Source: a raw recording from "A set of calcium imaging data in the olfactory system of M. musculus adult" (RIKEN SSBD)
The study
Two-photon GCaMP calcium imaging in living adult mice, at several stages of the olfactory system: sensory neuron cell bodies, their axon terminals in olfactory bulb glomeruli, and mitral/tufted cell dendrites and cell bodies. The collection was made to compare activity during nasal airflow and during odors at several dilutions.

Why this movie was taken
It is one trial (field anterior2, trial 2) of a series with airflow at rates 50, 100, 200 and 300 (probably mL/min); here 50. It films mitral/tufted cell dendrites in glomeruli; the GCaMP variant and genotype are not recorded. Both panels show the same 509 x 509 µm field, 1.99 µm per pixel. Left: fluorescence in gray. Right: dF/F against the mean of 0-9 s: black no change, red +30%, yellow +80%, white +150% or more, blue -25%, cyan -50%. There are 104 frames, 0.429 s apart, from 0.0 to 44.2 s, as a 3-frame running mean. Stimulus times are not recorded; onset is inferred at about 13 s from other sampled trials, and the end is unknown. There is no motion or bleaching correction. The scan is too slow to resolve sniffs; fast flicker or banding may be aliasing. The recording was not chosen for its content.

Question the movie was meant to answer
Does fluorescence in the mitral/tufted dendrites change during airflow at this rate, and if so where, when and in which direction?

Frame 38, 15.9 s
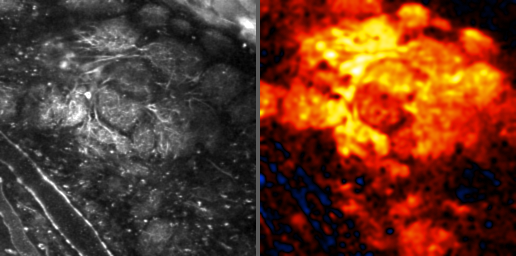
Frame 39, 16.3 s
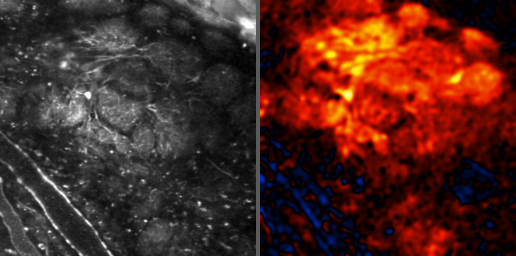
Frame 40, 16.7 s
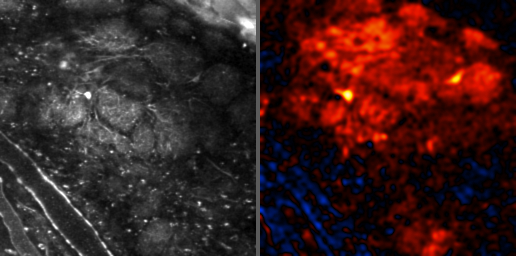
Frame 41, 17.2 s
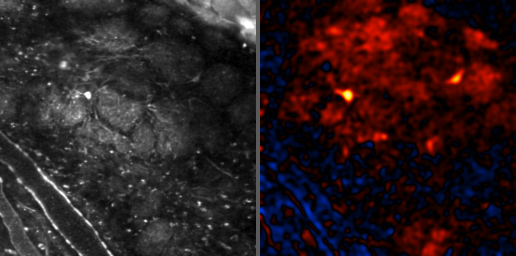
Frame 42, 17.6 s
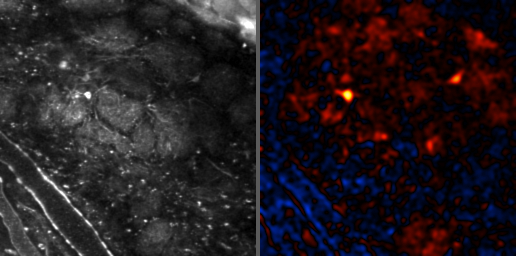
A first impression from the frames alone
The same dim glomerulus appears to dip during the airflow transient and then rise late. The frames show a compact patch slightly below baseline at 15.9 to 16.3 s while most tufts are still raised. At 28 to 36 s a weak gain (about +5% in the notes) appears at what looks like the same place and size. The notes treat these as two separate events. By inference, one set of sister output cells missed most of the onset excitation, was briefly inhibited or lost input, and was driven later. Early inhibition followed by delayed excitation is known for mitral/tufted odor responses. The notes report the late rise in other trials; whether the early dip repeats is not recorded. The dip is small and coincides with losses along the dilating vessel, so blood volume or focus could explain it.

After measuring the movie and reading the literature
One glomerulus dims during airflow, then brightens
In one field of one mouse's smell centre, a single cluster of output-cell dendrites dims for about eight seconds after an airflow response begins and later brightens for about ten seconds, in all six trials examined; why is untested.

What cannot be tested comes first. Stimulus times are not recorded, all trials seem to share one flow duration, and there are no no-flow trials, breathing traces, axon recordings of this field or drugs. The cause of the signal, and whether its late phase answers the end of flow, therefore remain inferences.

What is seen is robust within one field. Most mitral/tufted dendrites brighten sharply when airflow begins. One dim, glomerulus-sized patch brightens weakly, sinks below its resting level, and later rises above it, in 6 of 6 trials at four flow rates. The dip is -4.7 to -9.2% at 17-23 s and the rise +7.1 to +11.4% at 27-34 s, against baseline wander of 1.1% SD. Outlines drawn from other trials show that 80-95% of the rise area lies within the dip area. No equally dim disc elsewhere (0 of 437 in each trial) matched both phases.

The first reader's account needs three changes. At 15.9-16.3 s the dip is only starting (-0.1 and -4.8% in the main trial); it lasts to about 25 s. The patch does not entirely miss the onset, gaining 5-30%. And the rise may follow flow end: the whole field falls most steeply at 23.6-24.0 s in the three faster-flow trials, and the rise passes +4% at 27-29 s.

Some measurements go against a simple reading. Patch and vessel traces correlate at 0.58-0.74 in every trial, and at rate 50 their dips are alike in size. Some dim tissue also sinks, leaving as little as 2.3% of dip specific to the patch against one control. A blood-volume or focus contribution is therefore likely, though not as sole cause: vessel loss deepens with flow rate and the patch dip does not, and the rise exceeds dim controls by 5.7-16.5% in all six trials. A lower-left patch that was strongly excited at onset also rises late, so the late rise need not be a rebound from suppression.

Processing is unlikely to have made it. The running mean spans 1.3 s, no patch pixel is clipped to zero, and unregistered gray frames and the separate dF/F panel agree in sign.

The nearest paper opened, PMC13066794, describes mouse output glomeruli suppressed during odor and active after it. What may be new is the same reversal in one glomerulus with airflow alone. The source paper could not be read, so even this may be published.

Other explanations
1. Blood volume, vessel dilation or focus causes much of the dip (about 12%). FOR: at rate 50 the vessel-edge loss has similar size (-9 to -11%) and timing; patch-vessel r over 17-44 s is +0.58 to +0.74 in 6 of 6 trials. Dim control discs fall 0 to -7% in the 50 trials, so the excess dip over a single control is as little as 2.3% (50_2) and 2.8% (50_4). Field puncta also fell 7-10% at rate 50. AGAINST: vessel loss deepens with rate (rho -0.94) but the patch dip does not (rho +0.39, p=0.44; n=6, four rates); at 17-25 s in 300_3 the correlation reverses (-0.40); this rival does not predict a rise, which exceeds dim controls by 5.7-16.5% in every trial.
2. Two independent events (about 15%): suppression or adaptation in this patch, plus a later drive shared with the lower-left patch (breathing change, re-inhaled odor, centrifugal input). Not excluded.
3. Within the neuronal reading, reduced sensory input versus lateral or feed-forward inhibition: cannot be separated. PMC8059884 favours reduced glutamate input for odor suppression.
4. Display, averaging or low-signal artefact (under 3%): the 3-frame (1.3 s) running mean cannot make phases lasting 8-10 s; no zero-clipped pixels in the patch (minimum 6-10 grey levels); sign is the same in unregistered gray frames and the separate dF/F panel, 6 of 6. The shared 0-9 s baseline cannot produce opposite signs in turn. Unsubtracted detector offset would affect size, not sign. Averaging can blur onset times by about 0.4 s.

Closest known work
NEAREST, PMC13066794 (opened in passages): two-photon imaging of mouse M/T dendrites in glomeruli with Thy1-GCaMP6f; ON and OFF ensembles anticorrelated; OFF-responding glomeruli suppressed during odor, with rebound excitation, lasting seconds. Same: cell type, compartment, sign reversal, slow late phase. Differs: 5 s odors in awake mice. Left as new: the same sign reversal in one glomerulus with nominal airflow.
PMC8059884 (opened in passages): purely suppressed (7.2%) and biphasic (3.5%) glomerular glutamate signals to odors; M/T suppression nearly always mirrors suppressed glutamate. Differs: odor, short presentation.
PMC11908152 (opened in passages): suppressed M/T glomeruli, suppression growing with excitation. Differs: odor; here the dip did not grow with rate.
PMC13116878 (opened in passages): basal glomerular activity depends partly on nasal airflow; no such glomerulus in the passages read.
PMC3027679 (opened in passages): flow rate reshapes rat bulb unit activity; electrophysiology, respiration-locked patterns.
PMC4633092: tried, not available.

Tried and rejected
Motion: displacements too small. Circular outlining: outlines came from other trials. Neuropil spill-in: ring subtraction keeps both phases. Clipping, registration or colour-scale artefact: sign holds in unregistered gray and in the dF/F panel. Late rise unique to this patch: rejected, the lower-left patch rises too. Patch missing all onset excitation: rejected; the core peaks higher than the edge at rate 50. Blood volume as sole cause: disfavoured, not eliminated, given patch-vessel r of 0.58-0.74. Bigger dip giving bigger rise: not seen; r=+0.46, n=6, opposite sign. Puncta as inert reference: uninformative.

